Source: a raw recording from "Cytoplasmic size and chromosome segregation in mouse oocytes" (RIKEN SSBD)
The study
The authors artificially halve or double the cytoplasm of mouse oocytes, film controls alongside, and ask whether cytoplasmic volume matters for the spindle, which lacks centrosomes, and for chromosome behaviour in meiosis I.

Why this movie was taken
It is one of many recordings made to compare oocytes of different cytoplasmic size. Whether this oocyte is halved, doubled or a control was not recorded, nor was its stage at the first frame. Left panel: confocal fluorescence, a maximum projection of 11 planes 4 µm apart, so depth is lost. The archive names no markers: green (EGFP channel) is probably spindle microtubules and magenta (mCherry channel) probably chromosomes, both inferred. Right panel: transmitted light, middle plane only. Scale 0.119 µm per pixel, field 53 µm, so a large cell may not fit. There are 200 frames, about 5.03 min apart, from 0 to 1000 min; 23 are missing and black. Jumps of the whole field are probably the microscope re-centring on the chromosomes. Images are smoothed, gamma 0.8, with one fixed contrast per channel, so a weak channel can show mostly background; bleaching is uncorrected. Nobody chose this recording for what it shows, so it may be uneventful.

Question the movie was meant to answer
How do the spindle and chromosomes behave over time in an oocyte of this size, and does cytoplasmic size make a difference?

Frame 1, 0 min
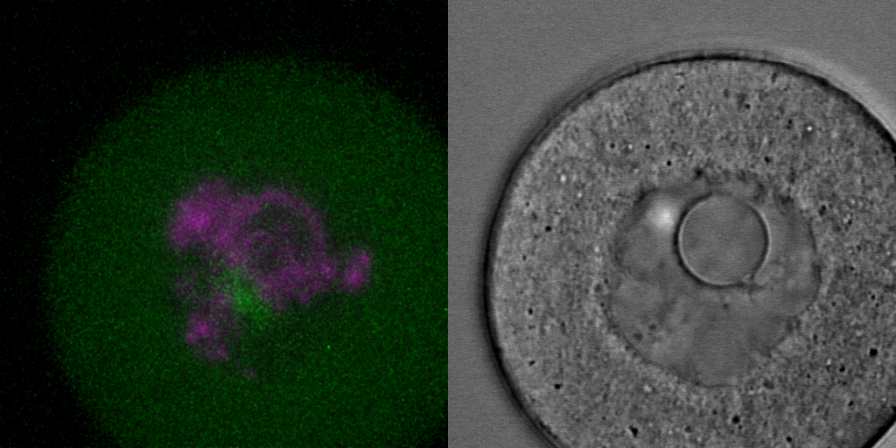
This is a mouse oocyte in prophase I, probably shortly before nuclear envelope breakdown. The nucleus, about 25 µm across, still keeps cytoplasmic granules out and holds a sharply bounded nucleolus. Its slightly wavy outline is not by itself a sign of loosening, because another oocyte of this dataset kept a wavy nucleus for about 7 h before breakdown. The chromatin is the better clue. The inferred chromosome marker forms a rim around the nucleolus plus separate clumps, consistent with condensing bivalents on the surrounded-nucleolus chromatin of a fully grown oocyte; two other oocytes of the set looked like this 15–20 min before breakdown. The probable microtubule marker is mostly diffuse, as expected of unpolymerised tubulin, with one brighter patch over the nucleus. This is probably a microtubule-organising centre on the envelope, as projection hides its depth. No spindle exists yet.

In mouse oocytes generally, CDK1 activation dissolves the envelope. Without centrosomes, many organising centres and chromosome-driven assembly build a microtubule ball, which motors sort into a bipolar spindle over hours. Bivalents then align, and homologues separate as a polar body is expelled.

The experiment asks whether cytoplasmic volume, which dilutes or supplies nuclear and spindle factors, alters this. The visible arc fits a diameter near 52 µm, smaller than a typical 70–80 µm oocyte, so this is possibly a halved cell, provided the plane lies near the equator.

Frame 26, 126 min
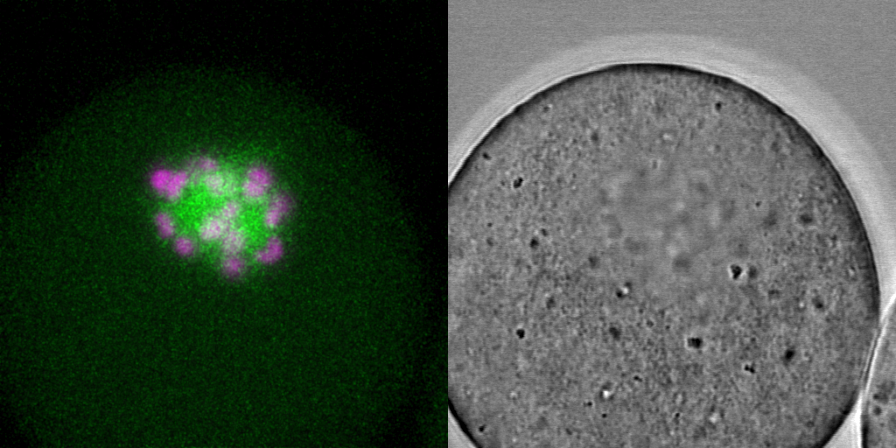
The oocyte has resumed meiosis and built a microtubule ball, with its bivalents now mostly displaced toward the outside. The nucleus and nucleolus were still distinct at 20 min and gone at 25 min, so envelope breakdown fell within that step. The chromatin then collapsed into a compact, brighter cluster with almost no microtubules through 35 min. Microtubules appeared around its edges by 40 min and surrounded it by 45–60 min. By 95–106 min the arrangement had inverted: separate bivalents ring a microtubule-rich core, together about 15 µm across.

In other mouse oocytes, Ran-GTP around chromosomes and organising centres drives this growth, and chromosomes move along microtubules toward the ball's surface. The same is probable here, though projection cannot tell a spherical shell from a belt seen end-on.

Little changed from 106 to 126 min, and clear poles are still absent. The centre of the assembly, about 20 µm from the nearest cortex in projection at 40–60 min, is now nearer 16 µm, so the ball is slightly eccentric. The outline suggests a diameter near 52–54 µm, keeping a halved oocyte plausible.

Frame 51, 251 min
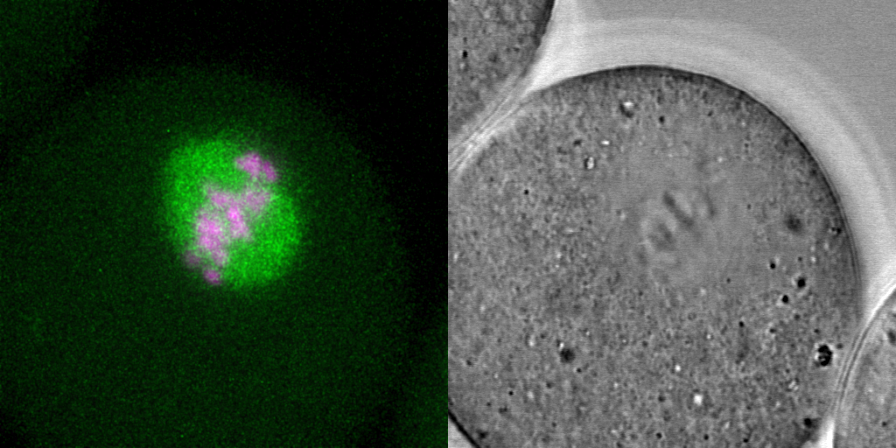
The oocyte has broken the ball's symmetry into a bipolar spindle and is now drawing its bivalents toward the spindle equator. Through 166 min bivalents still ringed a roughly round microtubule mass. It then stretched from about 16 to 25 µm by 196 min at a constant 13 µm width, with chromosome-poor, microtubule-rich ends on opposite sides by 191 min. The change took only about half an hour, nearly 3 h after envelope breakdown. In other mouse oocytes, kinesin-5 slides antiparallel microtubules apart, elongating the ball, while chromosomes form a belt around its equator (PMC12457643); organising centres also sort toward two broad poles. The same probably drives this.

Alignment followed elongation: scattered bivalents gathered by 231 min into a ragged band across the spindle, with outliers still at its margin. Bars in transmitted light lie roughly along the spindle axis, which fits bivalents being pulled toward both poles, although attachment itself is not visible. This is prometaphase nearing alignment, with no homologue separation.

The spindle settled from 25 µm to 21–22 µm by 216–241 min while both poles stayed in view, perhaps by compaction, and looks shorter still now, near 19 µm, perhaps by tilting out of plane. It remains about 16 µm from the cortex, with no clear migration over this interval.

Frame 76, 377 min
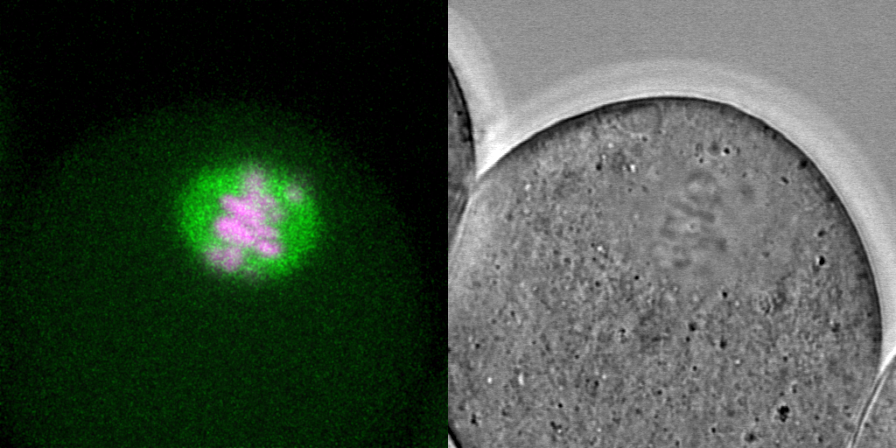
The bipolar spindle has turned in three dimensions while its bivalents have remained near the equator, so the oocyte is holding in late prometaphase or early metaphase I. Between 251 and 261 min the profile shrank from about 19 to a nearly round 15 µm. At 271 min about 20 separate bivalents lay spread across this microtubule disc, probably the plate viewed nearly end-on, and matching the mouse count of 20. By 286–291 min two microtubule-rich ends flanked a band again, too fast for likely collapse and rebuilding. The spindle may have swivelled, or the whole oocyte rolled.

Oblique views since then blur alignment: the chromosomes now form a thicker central mass with a few outliers, and homologues have not separated. Bivalents probably still oscillate and correct attachments while the checkpoint restrains APC/C, neither of which is visible here.

The spindle centre has crept from about 16 to 13 µm from the nearest cortex in projection. This could be early migration, in other mouse oocytes actin-driven, but tilt or focus could mimic it.

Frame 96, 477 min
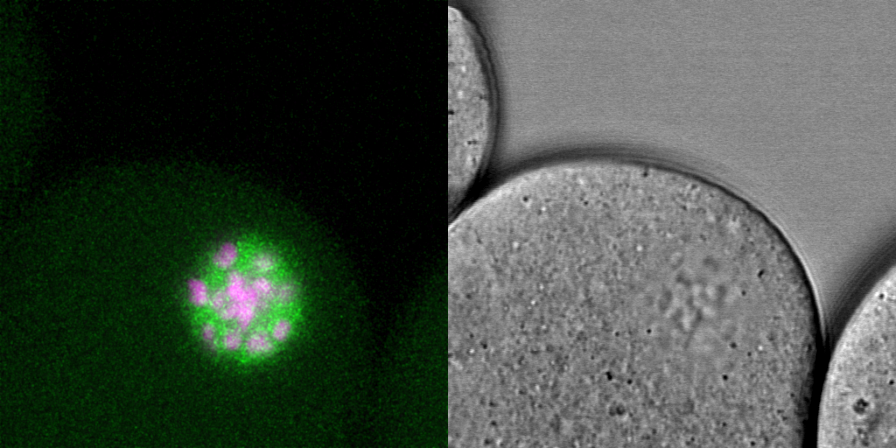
The oocyte still holds its homologues together in late prometaphase or metaphase I, about 7.5 h after envelope breakdown, while its spindle keeps changing orientation. The two broad poles swung round by roughly a quarter turn between 377 and 412 min, with the bivalents staying in a broad equatorial band. By 442 min the spindle appeared as a nearly round, 15 µm microtubule mass bearing a central chromosome cluster and a ring of separate bivalents, and it has largely kept that appearance.

This is probably another near end-on view of the plate: bivalents that appeared as bars along the axis at 412 min now look like rounded dots in transmitted light. True scattering is harder to exclude, because displacement toward a pole would be hidden along this axis. Rolling of the whole oocyte could equally cause the turn.

The spindle lies about 13–14 µm from the nearest cortex, a change too small to establish migration. Neither anaphase nor a polar body is visible, so the checkpoint may still be active.

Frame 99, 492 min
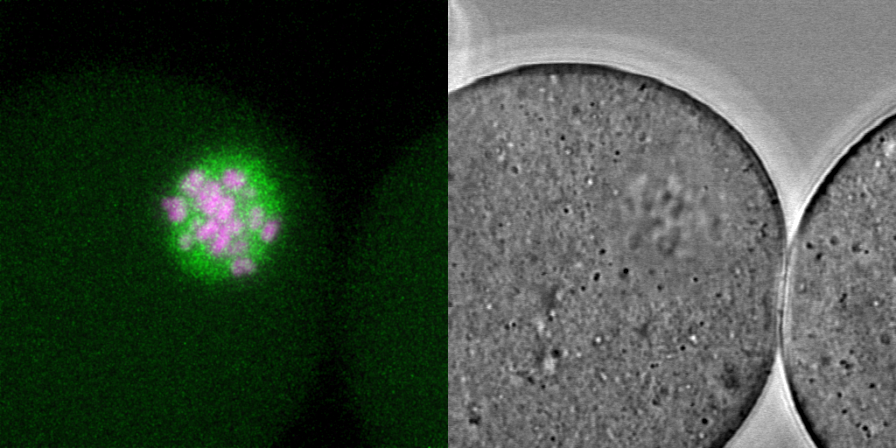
The oocyte is still holding its bivalents together in late prometaphase or metaphase I, and its spindle has probably begun tilting out of the end-on view. At 482 min a ring of bivalents still surrounded a central cluster on the microtubule mass. By 492 min most chromosomes lie in a broad oblique band, with chromosome-poor microtubule caps emerging on its two sides, one toward the nearest cortex and one toward the cell interior. So quick a return of two sides favours the earlier end-on plate over true scattering or loss of bipolarity. Individual bivalents may also have shifted, since a few remain at the margin.

Granules and focal plane changed too, so rolling of the whole oocyte remains possible. The spindle centre is about 12 µm from the cortex, which does not establish migration. A longer stretch of outline now fits a diameter near 52–53 µm, if this plane is equatorial, keeping a halved oocyte plausible. No homologue separation is visible.

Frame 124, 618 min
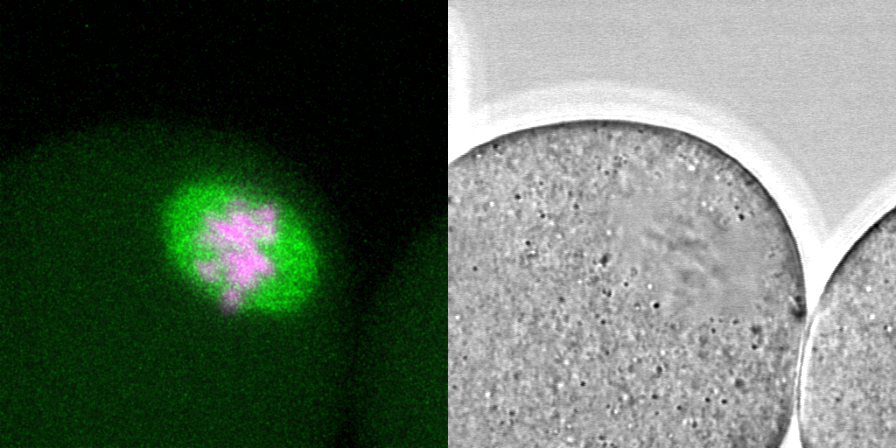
The oocyte is still in late prometaphase or metaphase I, almost 10 h after envelope breakdown, and its spindle has come round to a clear side view that confirms bipolarity. The tilt out of the end-on view at 492–497 min was brief: by 508–513 min bivalents again lay as dots across a nearly round microtubule mass. Two chromosome-poor ends emerged by 533 min, and by 618 min the spindle is a broad-ended barrel about 21 by 13–14 µm, lying roughly parallel to the nearest cortex and clear of cytoplasmic granules. The longer profile probably reflects turning, though some elongation is possible.

The bivalents form a thick, ragged equatorial band with an outlier at its edge, and bars along the spindle axis in transmitted light fit homologues under tension toward both poles. Attachment is not visible, so lingering checkpoint signalling is a guess. In full-sized mouse oocytes the response to a few misaligned chromosomes has been called weak (PMC3898714), but in half-volume oocytes a single bivalent can hold back anaphase (PMC3220673).

The spindle centre remains about 11–12 µm from the cortex, so no further migration is clear over this interval. No homologue separation or polar body is visible.

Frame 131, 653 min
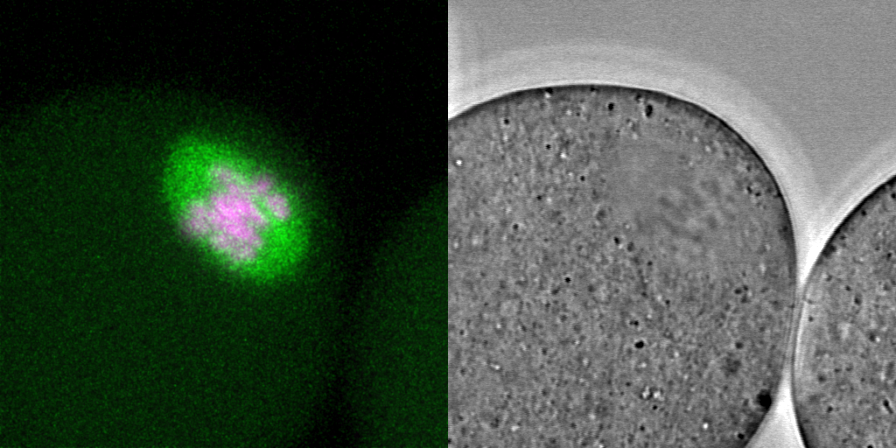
The oocyte is still in late prometaphase or metaphase I, more than 10 h after envelope breakdown, with a stable spindle but an unsettled chromosome band. The spindle remains a broad-ended barrel, about 22 by 13 µm, lying roughly parallel to the cortex with only a slight wobble of its axis.

The bivalents formed a fairly narrow band at 623 min, but the band loosened from 643 min. By 653 min several bivalents stand apart at its margins, although both spindle ends remain chromosome-poor. A modest tilt probably contributes, because the chromosomes look more like rounded dots than axial bars in transmitted light. The unchanged length does not exclude tilt in so wide a barrel. Outliers also changed position within minutes, so some bivalents may really be oscillating or correcting attachments, but rotation about the spindle axis could mimic this.

No two separating chromosome groups appear, so the loosening is not anaphase. The spindle centre is still about 11 µm from the cortex, giving no sign of migration over this interval.

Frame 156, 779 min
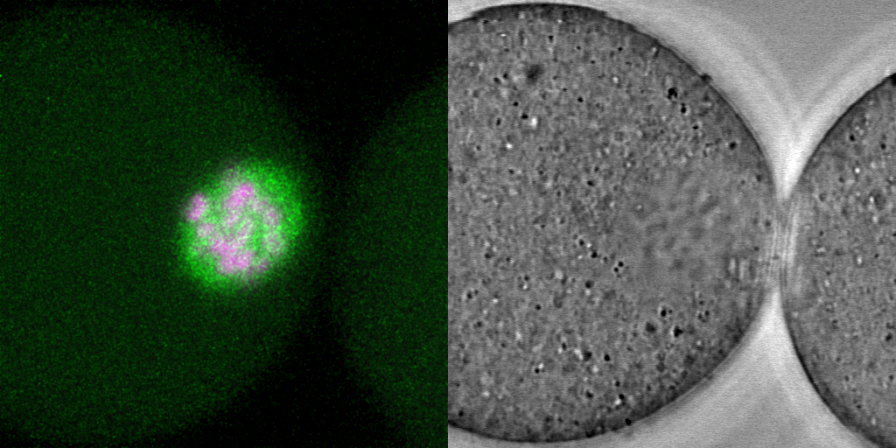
The oocyte remains in late prometaphase or metaphase I about 12.5 h after envelope breakdown, while its bipolar spindle keeps turning. Through 744 min the spindle swung within the plane as a 21–22 µm barrel. Its bivalents held a thick equatorial band, with axial bars in transmitted light suggesting continued tension toward both poles.

One bright bivalent, or a small cluster, stayed at the microtubule-poor edge of the band from 673 to 714 min. It may be weakly attached, but edge position alone does not show this.

From 749 min the spindle's profile shortened, and by 779 min it was nearly round, about 15–16 µm across, with bivalents spread as a ragged ring. This is again probably an end-on plate, by spindle swivelling or whole-oocyte rolling, though scattering along the viewing axis is not excluded.

No anaphase or polar body is visible. Two larger oocytes filmed the same day had separated homologues within about 7 h of breakdown; lingering checkpoint signalling or handling and imaging stress could explain the delay here. The spindle centre lies about 10 µm from the cortex, against about 20 µm at 40–60 min. The outline is near its full width in both periods, so the spindle has probably become more eccentric, though not by a rapid run to the cortex. The nearly complete outline supports a 50–52 µm diameter and a possible halved oocyte.

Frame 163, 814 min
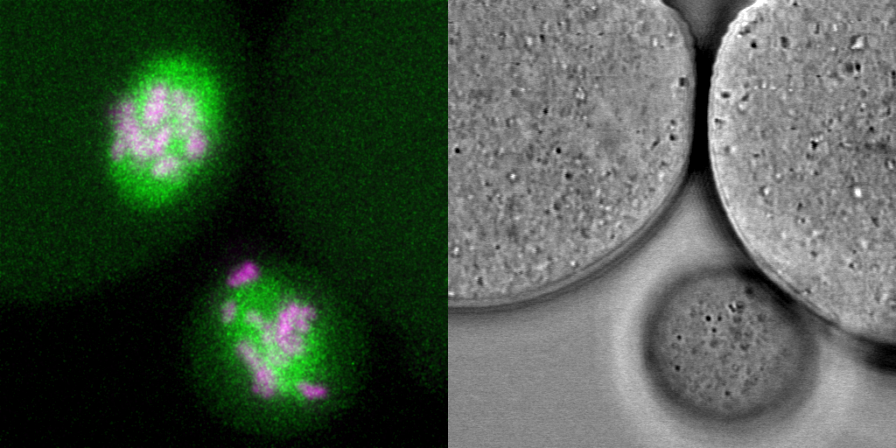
The oocyte remains in late prometaphase or metaphase I, about 13 h after envelope breakdown, and its spindle has begun turning out of the end-on view. At 784–789 min many separate bivalents lay dotted across a round microtubule disc. By 814 min the spindle is oval, about 18 by 13 µm, with chromosome-poor microtubule ends emerging on opposite sides, which again favours a tilted plate over lost bipolarity. The bivalents still form a broad central mass, with no homologue separation.

A second, much smaller cell, about 19–22 µm across, has drifted in from outside the field. It was not extruded by this oocyte, whose visible outline shows no budding. It carries its own microtubules and condensed chromosomes, several at or beyond the microtubule margin, without a clear plate. It may be a nuclear fragment left from micromanipulation, or another oocyte's polar body. The field probably jumped because tracking now includes its chromosomes, so the oocyte's displacement is not spindle migration.

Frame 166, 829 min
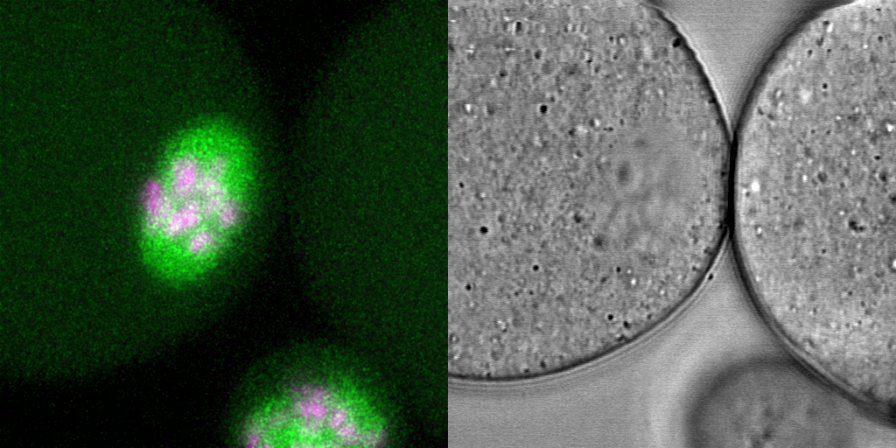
The oocyte is still in late prometaphase or metaphase I, about 13 h after envelope breakdown, and its spindle has turned a little further into side view. The profile is now about 20 by 12–13 µm, with wider chromosome-poor microtubule ends on both sides of the bivalents. This supports continued tilting out of the end-on view, although slight elongation is possible.

The bivalents remain separate in a broad central mass, and one lies at the microtubule-poor edge facing the cell interior. Oblique viewing probably contributes to this spread, so it does not prove misalignment. The chromosomes have not split into two groups and the cortex shows no bud, so anaphase is not visible. The spindle lies roughly parallel to the cortex and still about 10 µm from it.

The small cell's chromosomes were rearranged by 819 min, with a central cluster and outliers toward opposite sides, including a V-shaped element. Rolling of the cell probably explains much of so quick a change. It is now partly outside the field, leaving its origin unresolved.

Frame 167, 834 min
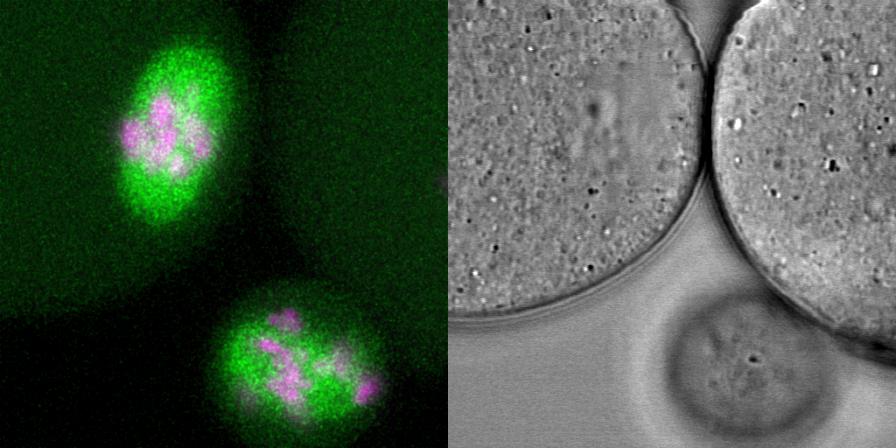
The oocyte is still in late prometaphase or metaphase I, and its spindle has probably tilted a little further into side view. The barrel now measures about 22 by 13 µm, as in the earlier side views, so turning explains the longer profile without requiring spindle growth. The bivalents have closed up slightly into a thick equatorial band, leaving wide chromosome-poor microtubule ends. This supports the view that oblique projection caused much of their spread at 829 min. A bright bivalent or small cluster remains at the microtubule-poor edge facing the cell interior, possibly weakly attached. Homologues have not separated into two groups, and the spindle remains 9–10 µm from the cortex.

The small cell, back in full view through a field shift, has kept its place beside the larger cells. Its chromosomes form an irregular central group, with separate clumps at its microtubule margin and no clear plate. Its microtubules are uneven but not convincingly bipolar, and its origin remains unresolved.

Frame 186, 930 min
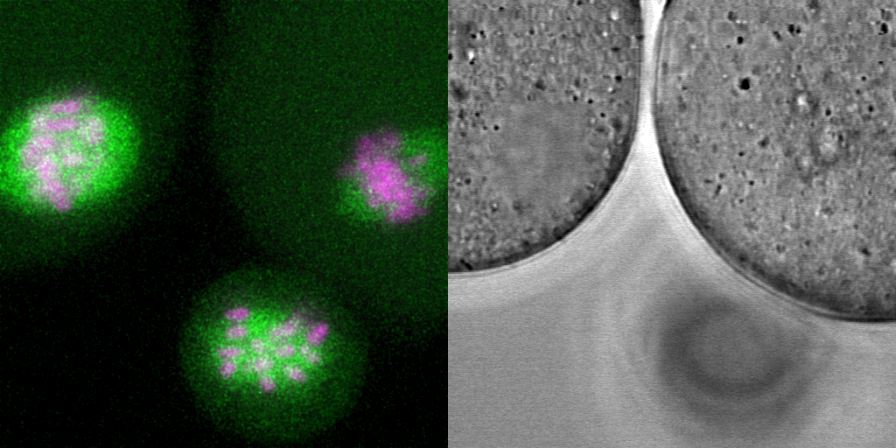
The oocyte still holds its bivalents together in late prometaphase or metaphase I, about 15 h after envelope breakdown, while its bipolar spindle has gone through another probable change of orientation. At 849 min the bivalents lay in a thick band between two chromosome-poor microtubule ends. By 899–915 min they were dotted across a nearly round microtubule mass. Now microtubule ends flank a slanted, broad chromosome mass again, so repeated tilting remains likelier than collapse and rebuilding. Bivalents near the edges still leave alignment uncertain, and no bud or separating groups mark anaphase. The delay continues, with its cause unresolved.

The small cell's chromosomes did not settle into a plate. At 884, 894 and 905 min they lay along most of an 18 µm microtubule mass, some at its ends; at 910 min the mass looked compact, about 11 µm, probably turned near end-on. At least a dozen separate bodies are visible, making a fragment with only a few chromosomes less likely, but not distinguishing a karyoplast from a polar body. In another oocyte of this dataset the first polar body also kept its chromosomes strewn along a microtubule array, so this pattern fits a polar body too.

The field shift also exposes part of a neighbouring oocyte's spindle, whose chromosomes form a compact cluster beside fainter microtubules, perhaps because it lies partly outside the imaged depth.

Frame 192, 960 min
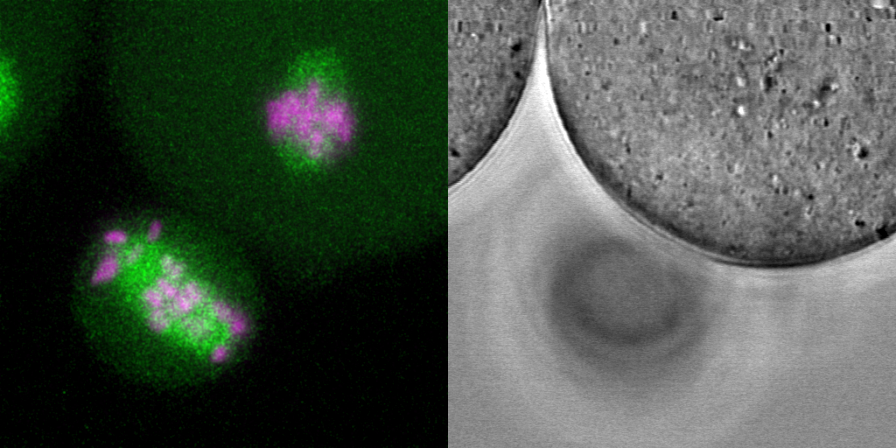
The small cell holds its chromosomes on an elongated, spindle-like microtubule array without gathering them at one equator. The array looks compact, about 11–12 µm across, at 945–950 min, then appears as a rod about 18 by 9–10 µm at 955–960 min. So quick a change probably means the cell or array turned from a near end-on view. The side view weakens the idea that projection alone makes the chromosomes look scattered: a central group lies between several chromosomes at each end. Chromosomes lay at the ends earlier too, so this is probably persistent misalignment rather than anaphase. The array nearly spans the 22 µm cell, so crowding against the cortex might hinder alignment, and handling damage could too. If the cell is a polar body, it may simply have no need to align.

The neighbouring oocyte, now in better view, has a compact chromosome band between two microtubule ends. Whether this is meiosis I or II cannot be told. If it is meiosis II, the small cell touching it could be its polar body. Granules in the middle plane suggest its spindle lies at another depth.

The originally followed oocyte showed no homologue separation through 945 min, and the part still in view at 950 min showed none either. Its chromosomes have since left the field, so its fate is unknown.

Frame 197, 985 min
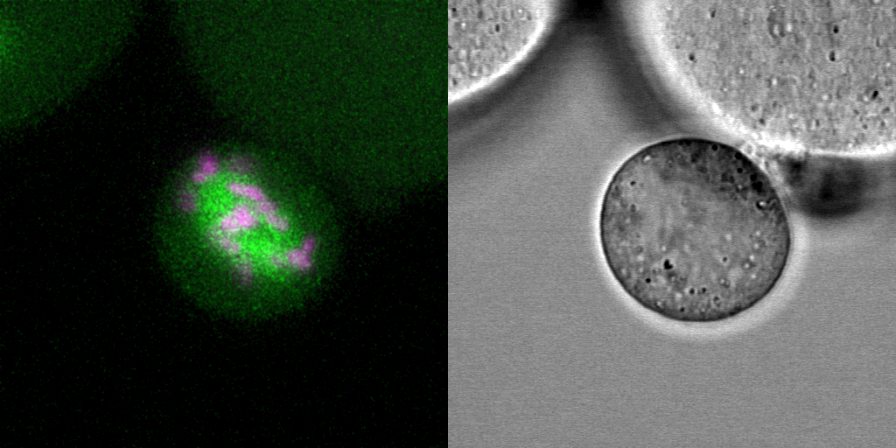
The small cell keeps its chromosomes spread along its microtubule array while the array turns end over end, so the misalignment looks real. The array swings steadily in one direction, through roughly half a turn in 25 min, yet remains about 20 µm long including the chromosomes. A central group persists between others at both ends, clearest at 980 min; by 985 min individual chromosomes look regrouped, probably partly because the array also rolled about its axis. Chromosomes remain in the middle and no furrow appears, so this is not recognisable anaphase.

Peripheral granules seem to shift in the same direction between 980 and 985 min, making whole-cell rolling likelier than an internally driven swivel. The focused outline confirms a rounded cell about 22 µm across with granular cytoplasm and no visible nucleus, but does not separate karyoplast from polar body.

The neighbouring oocyte's chromosomes faded between 970 and 985 min as the imaged depth moved toward the small cell. Their disappearance therefore says nothing about segregation.

